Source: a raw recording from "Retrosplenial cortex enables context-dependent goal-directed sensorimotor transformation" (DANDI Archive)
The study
Thirsty head-fixed mice can lick for water within 1 s of a 3 ms deflection of one whisker, rewarded only while one of two background noises plays (alternating every 20 trials); licking after a 10 ms tone is always rewarded. The study asks how context changes the flow of cortical activity from sensation to movement.

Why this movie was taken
One of many recordings, not chosen for what it shows. Awake mouse RD042; left dorsal cortex through cleared skull, widefield, single cells not resolved. GCaMP6f in layer 2/3 excitatory neurons (line inferred): brighter means more population calcium, but blood volume also alters brightness. One dF/F panel, each pixel's 25th percentile subtracted, black -2.6% to white +5.1%; no haemodynamic, motion or bleaching correction applied here. Anterior right, lateral up, midline along bottom; top right corner is outside the brain and can flicker. 200 frames, 0.15 s apart (15 raw frames averaged each), 0-29.85 s; lightly smoothed, enlarged 2x; pixels 27.8 µm (stated). Brown noise, whisker rewarded. Whisker deflections 2.9 and 18.6 s; first licks ~3.3 and ~18.9 s, both with water; other movements not listed. Approximate atlas positions (x from left, y from top, %): whisker S1 (36,42), whisker S2 (34,26), auditory (26,18), tongue/jaw S1 (61,41), tongue/jaw M1 (74,52), anterolateral motor (80,66), whisker M1/M2 (70,81), retrosplenial (43,90).

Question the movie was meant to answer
Does cortical fluorescence change around whisker deflections and licking in this context, and if so where and when?

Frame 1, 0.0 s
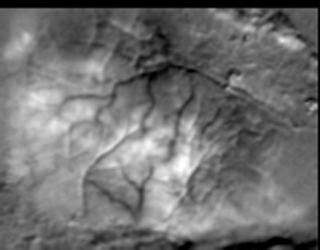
Layer 2/3 excitatory neurons across the left dorsal cortex report their pooled calcium here through GCaMP6f, so each area appears as a population signal rather than as cells. Normally a whisker deflection sends signals through brainstem and thalamus to whisker S1, with S2 and whisker motor cortex recruited soon after; tongue/jaw and anterolateral motor areas help plan and drive licking. Brown noise makes the coming deflection worth licking for, so the test is whether and where activity passes from whisker areas toward licking areas. At 0.15 s per frame, the earliest steps of that spread will blur together.

With the first deflection still 2.9 s away, the cortex is already unevenly active. Signal is raised in posterior cortex, probably visual areas, and in a patch between whisker S1 and the midline, probably limb and trunk somatosensory cortex. Whisker S1, tongue/jaw and anterolateral motor areas are nearer mid-level or lower. This pattern could reflect spontaneous activity or an unlisted movement such as a postural or limb adjustment; one frame cannot decide. Surface vessels stand out as dark branches, some with bright edges, so blood volume and slight brain movement probably contribute to the pattern alongside neuronal calcium.

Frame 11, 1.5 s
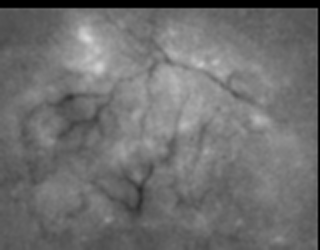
The cortex moves out of its initial active state before any whisker stimulus, but not in one smooth fall. Posterior, probably visual, cortex loses most of its raised signal by about 0.8 s. The probable limb and trunk somatosensory patch dips at 0.9 s, brightens again at 1.1-1.2 s, then loses half its signal by 1.5 s. GCaMP6f signals fade within a few hundred milliseconds once firing falls, so the rebound suggests renewed activity, perhaps feedback from a second brief body movement. Fine vessel edges sharpen and the dark midline rim returns at 0.9 s, just before the rebound, which supports brain movement then; the limb patch outlasts it and is therefore not just displacement.

The rest of the cortex shares the rebound. Auditory cortex rises most, to a peak near 1.4 s, as a second, more lateral focus joins one already present. Brown noise is playing, but no tone is listed, so this could be spontaneous or sound-related. Posterior cortex partly recovers at 1.2-1.4 s before dimming again. Whisker S1 rises no more than the hemisphere as a whole, and anterolateral motor cortex has no distinct focus.

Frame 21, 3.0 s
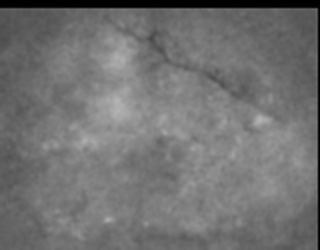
Whisker S1 and S2 now respond to the deflection. Neither has a separate focus at 2.7 s, but by 3.0 s, about 0.1 s after the stimulus, a patch brightens at each atlas position. Thalamic input probably excites S1, with S2 recruited through S1 and its own thalamic input; both appear within one sample, so their order is unresolved. This precedes the first lick at about 3.3 s and is too fast for a typical blood-volume response, favouring sensory-evoked calcium. Smaller foci posteromedial to S1 may be parietal or higher visual cortex. Whisker motor, tongue/jaw and anterolateral motor areas show no clear new focus; a bright spot near anterolateral cortex was already there.

Beforehand, posterior cortex dims to a minimum near 2.2 s, then recovers. Its vessels are initially dark too, so this may be a delayed blood-volume increase after its earlier activity, reduced firing, or both. The auditory signal wanes, briefly returns near 2.5 s and then fades, so its fluctuation is not tied to the deflection.

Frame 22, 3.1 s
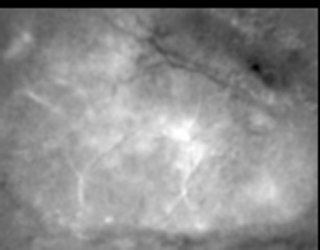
A general rise covers nearly the whole hemisphere within one sample, about 0.25 s after the deflection and just before the listed first lick, and limb cortex stands out from it. The strongest new signal is not in whisker cortex but in two adjoining patches posteromedial to tongue/jaw S1, probably forelimb and hindlimb somatosensory cortex; forelimb cortex gains about 2% more than the hemisphere as a whole. This suggests that the mouse has begun a body or limb movement along with its lick, with sensory feedback and motor commands both driving these neurons. In a related delayed-licking task, limb and trunk areas also become active before the lick (PMC8285666).

Whisker S1 and S2 keep the lead they gained at 3.0 s but gain nothing beyond the general rise. A weaker focus appears in medial frontal cortex, between the anterolateral and whisker motor positions, consistent with motor recruitment. Tongue/jaw areas and anterolateral cortex brighten diffusely, without a clear peak.

Vessels turn bright and the midline rim darkens, so brain movement contributes. A calcium-insensitive control mouse in this dataset brightens by a similar 1%, almost uniformly, around its lick, so the diffuse part need not be neuronal; the limb excess is harder to explain that way. The order fits sensation before movement, but does not show that whisker activity triggered the lick.

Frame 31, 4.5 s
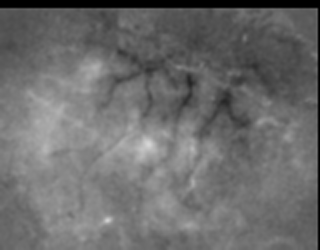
Forelimb and hindlimb somatosensory neurons keep driving the strongest response after the first lick: their adjoining patches merge and stay very bright from 3.3 to 3.9 s, far outlasting the 3 ms deflection. Sustained body movement, with its sensory feedback and motor commands, probably maintains this activity, though the display saturates and hides the true peak. A smaller focus develops lateral to these patches from 3.3 s and is brightest near 3.5 s. It lies posterolateral to the tongue/jaw S1 position, so orofacial feedback from licking or drinking is plausible. Anterolateral motor cortex stays diffusely raised without a sharp focus.

Activity then collapses quickly from 4.1 s. By 4.5 s, weak patches remain in probable trunk cortex, near S2 and in posterior cortex. The midline rim recovers as limb signal falls, suggesting the movement ended. Lateral and anterior vessels darken together, consistent with dilation following activity, although brain movement may contribute; rising blood volume could therefore exaggerate the late dimming.

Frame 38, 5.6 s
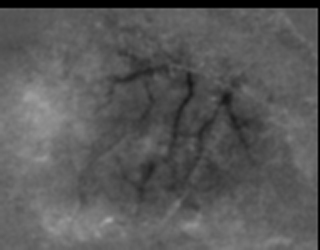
Limb and trunk somatosensory neurons become active again briefly, and then their signal fades while blood volume probably catches up with the earlier response. The trunk patch strengthens by 4.7 s, and by 4.8 s activity extends forward into probable forelimb cortex, while posterior, probably visual, cortex also brightens. No whisker deflection occurs here, so another body movement is a likely cause; my earlier suggestion that movement had ended by 4.5 s may apply only to the first bout. The focus between S2 and auditory cortex also persists to 4.8 s, then fades.

Most of this signal drops by 5.1 s, leaving small limb remnants until 5.4 s. Lateral vessels and tissue around the anterior branches, between tongue/jaw S1 and M1, darken most at 5.1-5.3 s. A dark branch then emerges medial to the trunk patch and deepens by 5.6 s. This delay of about 2 s after the lick-related activity began fits vascular dilation absorbing light, and a calcium-insensitive control mouse in this dataset shows similar dark vessels and tissue after licking, so the dimness need not mean neuronal inhibition. Posterior and retrosplenial cortex remain modestly raised.

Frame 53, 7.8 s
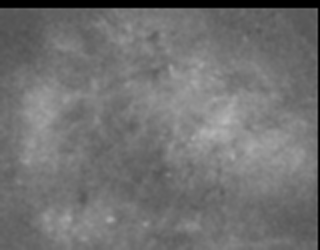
The cortex recovers from its post-movement dimming, then tongue/jaw areas become active again with no listed stimulus. The lateral and anterior vessels lose most of their darkness by 6.3-6.6 s, consistent with dilated vessels narrowing as blood volume settles, although brain position could also be returning. Limb somatosensory cortex recovers more slowly. A diffuse dark zone there is most obvious around 6.0-6.3 s and fades only by 7.5-7.8 s, perhaps because the strongest earlier response left the longest vascular aftermath; reduced firing could contribute.

Other areas fluctuate separately. Auditory cortex brightens by 6.3 s, posteromedial and retrosplenial cortex around 6.6 s, and probable visual cortex fades, then peaks again near 7.5 s, suggesting spontaneous or behavioural-state activity.

Anterior cortex just beside the anterolateral motor position is raised from about 6.3 s. By 7.8 s a brighter focus appears between tongue/jaw S1 and M1, probably reflecting renewed licking or jaw movement, since only first licks are listed.

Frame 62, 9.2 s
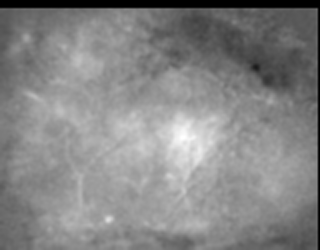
Limb somatosensory cortex launches another strong response with no whisker deflection listed, so this is probably a spontaneous body movement. It comes in two stages. From 8.1 to 8.4 s, activity shifts from the tongue/jaw S1-M1 border across tongue/jaw S1 and concentrates posteromedially, in probable forelimb cortex, perhaps as an orofacial movement gives way to a limb movement. That focus weakens by 8.7 s without forelimb cortex returning to rest, while posterior visual cortex has already dimmed. Auditory cortex brightens at 9.0 s, as it has before without a listed tone.

At 9.2 s forelimb cortex surges, doubling its signal within one sample, with a weaker rise in probable hindlimb or trunk cortex, a diffuse rise elsewhere and a faint medial frontal focus. Whisker S1 and S2 gain nothing beyond the diffuse rise, unlike after the first deflection. The limb pattern otherwise closely resembles 3.1 s, strengthening the view that the widespread signal then was largely movement-related rather than specific to the whisker stimulus. Posterior vessels turn bright and the anterolateral margin darkens sharply, so the brain probably shifts too, inflating part of the global change.

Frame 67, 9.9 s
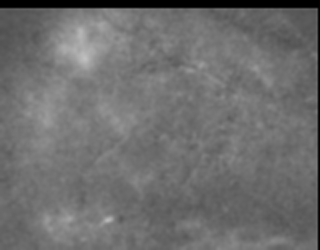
Forelimb somatosensory neurons peak and fall within about half a second, a shorter bout than after the first lick, consistent with a brief movement that ends without sustained feedback. Forelimb cortex stays very bright to 9.3 s, when the medial frontal focus is also clearest, suggesting shared motor recruitment; both weaken by 9.4 s. The remaining activity shifts posteromedially through probable hindlimb cortex at 9.6 s to a faint trunk or parietal patch at 9.8 s. This could reflect changing body feedback, or simply slower decay there.

A small focus just anteromedial to the whisker S1 position stands out from 9.4 to 9.8 s with no deflection listed, so self-generated whisking or facial contact is plausible. Posterior vessels switch from bright to dark by 9.4 s as the anterolateral margin recovers, fitting brain movement reversing.

As limb cortex quiets, auditory cortex builds from 9.6 s to become the strongest area at 9.9 s. No tone is listed, so the rise is probably spontaneous, or related to the noise or self-made sound.

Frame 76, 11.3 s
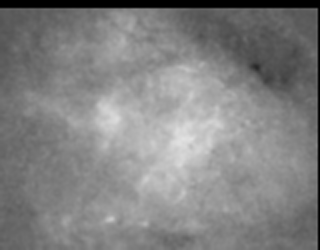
Limb somatosensory cortex passes through another post-movement trough, then the mouse probably starts a new movement that also engages whisker S1. The trough spreads across forelimb and hindlimb cortex from 10.2 s and is deepest near 10.4-10.5 s, just over 1 s after the 9.2 s surge. Its repeated place and delay favour increased blood volume, though reduced firing could add. Meanwhile auditory cortex stays active, weakens and rebounds by 10.8 s, and a patch between tongue/jaw M1 and anterolateral motor cortex rises at 10.2 s, then fades.

Between 10.8 and 11.1 s, much of the hemisphere brightens. Unlike at 9.2 s, whisker S1 forms a distinct peak, beside activity in and around tongue/jaw S1 and forelimb cortex. With no deflection listed, self-generated whisking with facial or limb movement is plausible, so strong whisker S1 activity is not unique to the stimulus. By 11.3 s whisker S1 persists while limb activity strengthens and extends posteromedially. The darkened anterolateral margin again indicates brain motion, which could inflate the global rise.

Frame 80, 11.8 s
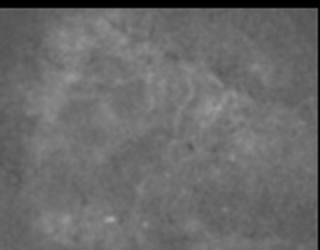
Whisker S1 and limb somatosensory neurons quiet together, so the bout that began near 11.0 s was probably a brief self-generated movement, with no sustained feedback afterwards. Both areas fade progressively: whisker S1 is a weak remnant by 11.6-11.7 s and has no distinct peak by 11.8 s, while forelimb cortex loses its focus over the same period. A decline over about half a second is what GCaMP6f decay would give if firing dropped sharply near 11.3 s. The anterolateral margin recovers by 11.4 s, well before the patches fade, so brain displacement cannot explain the whole signal, though vessels remain bright-edged.

A dim band now runs between whisker S1 and limb cortex. It may be the start of the blood-volume trough seen after earlier bouts, or simply lower activity. Modest signal remains in auditory and lateral posterior cortex, and in small patches near the tongue/jaw S1-M1 border and tongue/jaw M1, where weak orofacial activity is possible.

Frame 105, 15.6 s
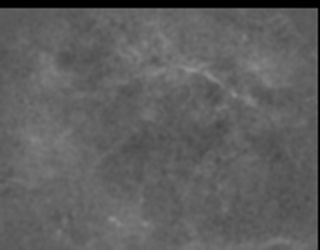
Limb somatosensory cortex goes through another trough and then at least two new surges, all without a listed whisker deflection, so self-initiated body movement remains the likeliest driver. By 12.4 s the dim band noted earlier has widened across whisker S1 and limb cortex, about 1.3 s after the last bout began. This matches the earlier delays and again favours blood volume, with reduced firing possible. Auditory cortex peaks meanwhile.

Forelimb and probable hindlimb cortex brighten by 13.1 s, weaken by 13.8 s, surge again by 14.4 s, become diffuse by 15.0 s and are dim by 15.6 s. Whisker S1 shows no distinct peak. The anterolateral margin darkens with both surges, and vessels and midline rim shift strongly at 14.4 s, so brain motion inflates the global rise.

Posterolateral, probably visual, cortex follows its own course: bright at 13.1 s, below its surroundings at 13.8 s while limb signal persists, then bright again at 15.0 s. Separate visual or arousal-related input is plausible.

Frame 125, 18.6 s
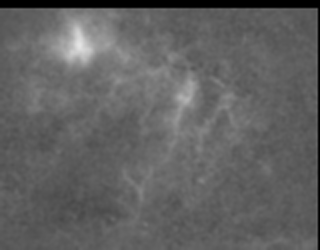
Limb somatosensory cortex makes one more small surge and then falls quiet before the second deflection, while auditory cortex becomes the most active area. Limb cortex is dim at 16.1 s, about 1.7 s after the last surge began, again consistent with raised blood volume. Forelimb and hindlimb cortex then brighten together at 16.8 s within a broad rise, with no deflection listed, so another brief body movement is likely. A flash along the anterolateral vessel at 16.6 s, too thin and sharp for a neuronal population, supports brain movement just beforehand. The vessel branches are already bright before the flash and stay so, perhaps from displacement or from vessels narrowing as blood volume falls.

A focus beside tongue/jaw S1 appears by 17.1 s, is strongest near 17.4 s and is clear again at 18.6 s; orofacial activity is plausible, though it abuts a bright vessel. Posterior, probably visual, cortex peaks near 17.0 s and is dim by 17.6 s.

Auditory cortex lights up in two foci by 18.1 s, so its activity began before the deflection. It steps up again, into one compact focus, in the 18.6 s sample that contains the deflection; a contribution from that event cannot be excluded, although auditory cortex made no such step at 3.0 s. Whisker S1 and S2 begin a slight rise without a distinct focus, since this sample may barely include the stimulus.

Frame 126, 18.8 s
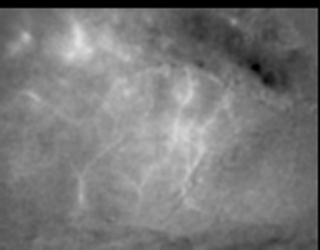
Much of the hemisphere brightens about 0.15 s after the second deflection and just before the listed first lick, so sensory and movement-related signals fall almost into one sample. Whisker S1 and S2 rise in this sample by about as much as after the first deflection, roughly 1.3-1.7%, with a small focus just anterolateral to the S1 position. Because the whole hemisphere rises by about 1% at once, less of that stands out: since the last sample before the stimulus they have gained nearly 1% beyond their surroundings, against just over 1% at 3.0 s. A whisker-evoked response is therefore likely, but unlike at 3.0 s it does not stand apart before the general rise.

The clearest new broad patch is in probable forelimb cortex, posteromedial to tongue/jaw S1, as in the earlier movement bouts, suggesting that body movement has begun with or just ahead of the lick. The focus beside tongue/jaw S1 persists, while anterolateral motor cortex rises less than the hemisphere as a whole. Auditory cortex stays at its raised level, and a small new focus appears posterior to it.

The anterolateral margin and midline rim darken as vessel branches brighten, so brain movement probably inflates the global change and could mask part of the whisker peak.

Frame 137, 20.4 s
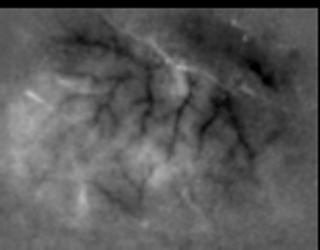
Limb and orofacial somatosensory cortex stay strongly active after the lick, and then vascular dilation probably takes over the signal. By 19.1 s, about 0.2 s after the first lick, separate peaks mark the focus lateral to tongue/jaw S1, forelimb cortex and probable hindlimb cortex, consistent with feedback from licking combined with body movement. These peaks blur by 19.4 s as the surrounding cortex brightens, but limb signal does not fall. Forelimb cortex climbs further, to the display limit at 19.8 s, while the lateral focus weakens, suggesting renewed or stronger body movement as orofacial feedback wanes. Whisker S1 stays raised to about 19.7 s but no more than its surroundings, so it adds no separate later response. Anterolateral motor cortex rises only diffusely, and auditory activity has largely faded by 19.1 s.

Activity collapses by 20.1 s, leaving limb remnants and modest posterior signal at 20.4 s. The midline rim recovers by 20.1 s, yet the lateral and anterior branches keep darkening afterward, about 1.5 s after the lick, favouring dilation over displacement alone, as after the first lick.

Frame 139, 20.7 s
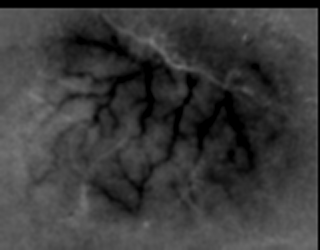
Vascular dilation now dominates the signal as the last neuronal activity fades. The limb remnants, the focus lateral to tongue/jaw S1 and the posterior signal all weaken by 20.6 s and have little contrast left by 20.7 s, fitting GCaMP6f decay after the movement bout.

Over the same two samples, the lateral and anterior surface branches darken and broaden without moving or gaining a bright edge, and the medial branches bordering limb and trunk cortex emerge as continuous dark lines. These are probably pial arteries filling with more light-absorbing blood. Tissue between them dims too, as expected if smaller vessels also dilate, though reduced firing could add. The darkening comes about 1.8 s after the lick and 0.9 s after the forelimb peak, so both may contribute.

The anterolateral margin stays dark and changes little meanwhile, so brain displacement, which is probably still present, does not explain the progressive vascular change. Whisker S1 shows no late response, but absorption here could hide a weak one.

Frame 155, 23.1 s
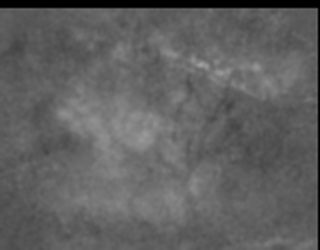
The cortical blood supply overshoots and then recovers. The surface branches broaden until about 21.1 s, and from 21.0 s, about 2 s after the first lick, the tissue between the anterior ones darkens into one pool centred near tongue/jaw M1, which lasts to about 21.9 s. The branches darkened before this tissue did, which fits arterial dilation followed by filling of smaller vessels, although the display clips the deepest values. A calcium-insensitive control mouse in this dataset forms a comparable pool after licking, there over probable limb cortex, so the vascular reading is strong but the site differs between animals. Here licking-related demand is plausible, although calcium rose only diffusely; suppressed firing could exaggerate the pool.

Posterior, probably visual, cortex stays relatively bright until 21.6 s, then dims by 21.9 s as the darkening widens across whisker and limb cortex. The branches narrow and fade by 22.4-22.6 s and are nearly gone at 23.1 s, as blood volume settles.

By 23.1 s, patches brighten posteromedial to whisker S1, probably trunk or limb cortex, with weaker posterior and medial signal. Renewed neuronal activity probably adds to vascular recovery, because the patches now exceed their surroundings. No whisker deflection is listed.

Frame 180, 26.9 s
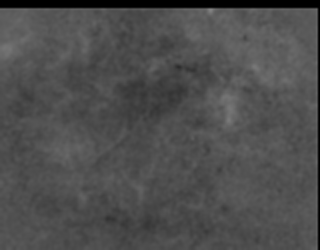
Cortical activity passes through several areas, and limb somatosensory cortex then makes two surges, with no whisker deflection listed. The patches around and behind whisker S1 spread at 23.3-23.4 s to include S2 and probable hindlimb cortex, then fade by 23.9 s, so S1 and S2 can also rise together without a deflection. Posterior, probably visual, cortex is active in separate foci at 23.7 s but dim by 24.3 s, when a compact auditory focus is present. As before, these areas fluctuate independently of the whisker stimulus.

At 24.6-24.8 s forelimb cortex surges within a broad rise that takes in tongue/jaw S1 and, by 24.9 s, posterior cortex. It fades over about half a second while auditory cortex peaks at 25.2 s. A second surge at 25.5-25.6 s is equally strong but concentrates in forelimb and probable hindlimb cortex, reaching the tissue just medial to whisker S1, with a weak medial frontal rise. Two self-initiated movements are likely, the first perhaps with an orofacial component; the anterolateral margin darkens both times, again suggesting brain motion.

Activity collapses by 26.3 s, leaving a faint limb remnant. A dim zone beside tongue/jaw S1 then spreads toward whisker S1 by 26.9 s. It covers tissue active at 24.6-24.9 s, so delayed blood volume is plausible, with reduced firing possible. A small patch just lateral to tongue/jaw M1 could reflect renewed jaw activity.

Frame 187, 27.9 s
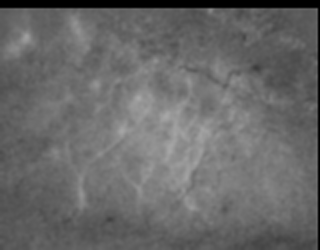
The mouse probably starts another self-generated movement, because no whisker deflection is listed here, yet a wide central region lights up within one sample at 27.9 s. The rise spans probable forelimb and hindlimb cortex, with small foci just anterior and medial to the whisker S1 position, so whisking or facial contact may accompany it. Vessel branches brighten and the anterolateral margin darkens at the same moment, so brain movement exaggerates the change.

Frontal activity comes first. By 27.2-27.3 s, patches near tongue/jaw M1 and the anterolateral motor position are raised, about 0.6 s before the limb surge. They could reflect orofacial movement or motor preparation, but a separate fluctuation is equally possible. Probable visual cortex rises with them and is dim by 27.8 s.

Tissue at the auditory position is dim at 27.2 s, then a focus just lateral to it appears by 27.6 s, before the surge. The dim zone near whisker S1 fades by 27.6 s, consistent with blood volume settling.

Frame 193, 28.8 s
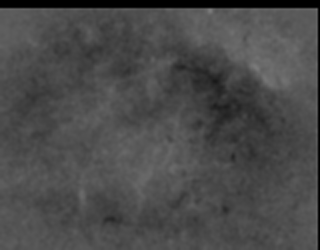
The mouse's movement bout runs its course: activity sweeps posteromedially across somatosensory cortex, then gives way to probable vascular dilation. At 28.1 s the signal is strongest just anterior to the whisker S1 position, merging with forelimb cortex. By 28.2 s it centres on forelimb cortex, with a diffuse medial frontal patch suggesting motor recruitment. By 28.4-28.5 s it has narrowed to probable hindlimb or trunk cortex, and a separate patch posterior to whisker S1, perhaps parietal, outlasts much of it until 28.7 s. Changing body feedback could produce this order, as could slower decay posteriorly. The anterolateral margin recovers by 28.4 s while these patches persist, so displacement alone does not explain them.

By 28.8 s, branches and tissue darken together between tongue/jaw S1 and M1, about 0.9 s after the surge and 1.6 s after the earlier frontal activity. The same site was darkest after both licks; its return without a listed stimulus means it need not be specific to rewarded licking, though unlisted licks remain possible.

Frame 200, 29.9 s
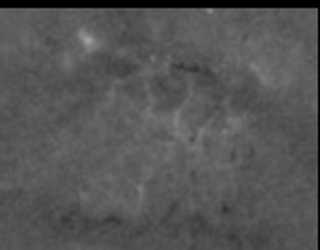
Blood volume over tongue/jaw cortex peaks and then settles, while auditory neurons become active alone. The dark pool between tongue/jaw S1 and M1 is deepest at 28.9-29.1 s, shrinks by 29.4 s and is nearly gone by 29.7 s, leaving one dark lateral vessel segment. Several medial branches turn brighter than the tissue instead, consistent with vessels narrowing below their usual calibre, or slight displacement. This cycle is quicker than after the second lick, as a smaller bout might produce.

Auditory cortex has a compact focus by 29.4 s that fades slowly through 29.9 s, again with no listed tone. A faint patch at tongue/jaw M1 from 29.7 s could be renewed orofacial activity or recovery of the pool. Limb and whisker cortex stay quiet.

Across the movie, whisker S1 and S2 rose together, beyond their surroundings, at both deflections, but only the first response stood apart from the movement-related rise. Limb surges accompanied both licks but also recurred without stimuli, so movement probably explains most widespread signal; two trials cannot isolate the context's effect.

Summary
Layer 2/3 populations in the left dorsal cortex report sensation and movement through calcium, and vascular dilation then dims the same tissue. Before any stimulus, posterior and limb cortex fell from an active state, with a brief rebound (0-1.5 s). The first deflection (2.9 s) raised whisker S1 and S2 at 3.0 s. By 3.1 s most of the hemisphere had brightened, most strongly probable forelimb and hindlimb cortex, which stayed high until about 3.9 s. Limb surges, smaller except at 9.2 s, came near 9.2, 11.1, 13.1, 14.5, 16.8, 24.7, 25.6 and 28.0 s with no deflection, probably with self-initiated movements. The second deflection (18.6 s) was followed by a broad rise at 18.8 s that contained a smaller whisker S1 and S2 excess, and by limb activity that lasted to 19.8-20.0 s, when forelimb cortex peaked. Dark vessel branches and tissue troughs followed many bouts by about 1-2 s, most strongly at 20.7-22.2 s. Auditory and probable visual cortex often changed on their own schedules, and auditory cortex was the main active area at the end.

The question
Partly. Fluorescence changes around both deflections and licks. At 3.0 s, whisker S1 and S2 form distinct foci before the first lick, just over 1% above their surroundings, the best evidence for a whisker-evoked response; a calcium-insensitive control mouse shows no such foci after a deflection. By 18.8 s the same two areas gain nearly 1% beyond a general increase, so a second response is likely but less certain, since they rose similarly at 23.3 s without a deflection. Around licking, probable limb cortex dominates (3.1-3.9 and 18.8-20.0 s), with a focus near tongue/jaw S1 at 3.3-3.6 and 19.1 s; anterolateral motor cortex rises only diffusely. Limb surges without deflections (9.2, 28.0 s) show that widespread signal is not stimulus-specific, and the control mouse brightens diffusely by about 1% around its licks, so the diffuse part need not be calcium. Brain motion and blood volume contribute, and sampling blurs the order of areas. Two rewarded trials cannot show a context effect. In another clip of this mouse under unrewarded pink noise, deflections were also followed by licks and limb signal, so these features are not unique to the rewarded context.

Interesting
1. Auditory cortex repeatedly forms compact foci without a listed tone (9.9, 18.6, 29.4-29.9 s), often while limb cortex is quiet, though not at 1.2 or 25.2 s. This could be spontaneous activity, a response to noise fluctuations or self-made sound, or release from movement-related suppression. Recurrence: fairly sure; cause: unsure. Test by aligning activity to recorded sound and body video, with and without noise.

2. A dark pool beside tongue/jaw M1 follows both licks (5.1-5.3 and 21.0-21.9 s) and recurs at 28.8-29.1 s without a stimulus, although calcium there rose only diffusely. Blood supply may extend beyond visible layer 2/3 activity, perhaps reflecting deeper-layer or arousal-related drive. A calcium-insensitive mouse forms a comparable pool after licking, but over probable limb cortex. Vascular origin: fairly sure; mismatch: tentative. Test with calcium-independent excitation or reflectance imaging, and deep-layer recordings.

3. Whisker S1 peaks at 11.1 s without a deflection while S2 rises no more than its surroundings, whereas both deflections raised S1 and S2 together. Self-generated whisking might drive S1 more than S2, so joint activity could help to mark an external touch; the joint rise at 23.3 s argues against a strict rule. Low confidence. Test with whisker video and many trials sorted by prior movement.

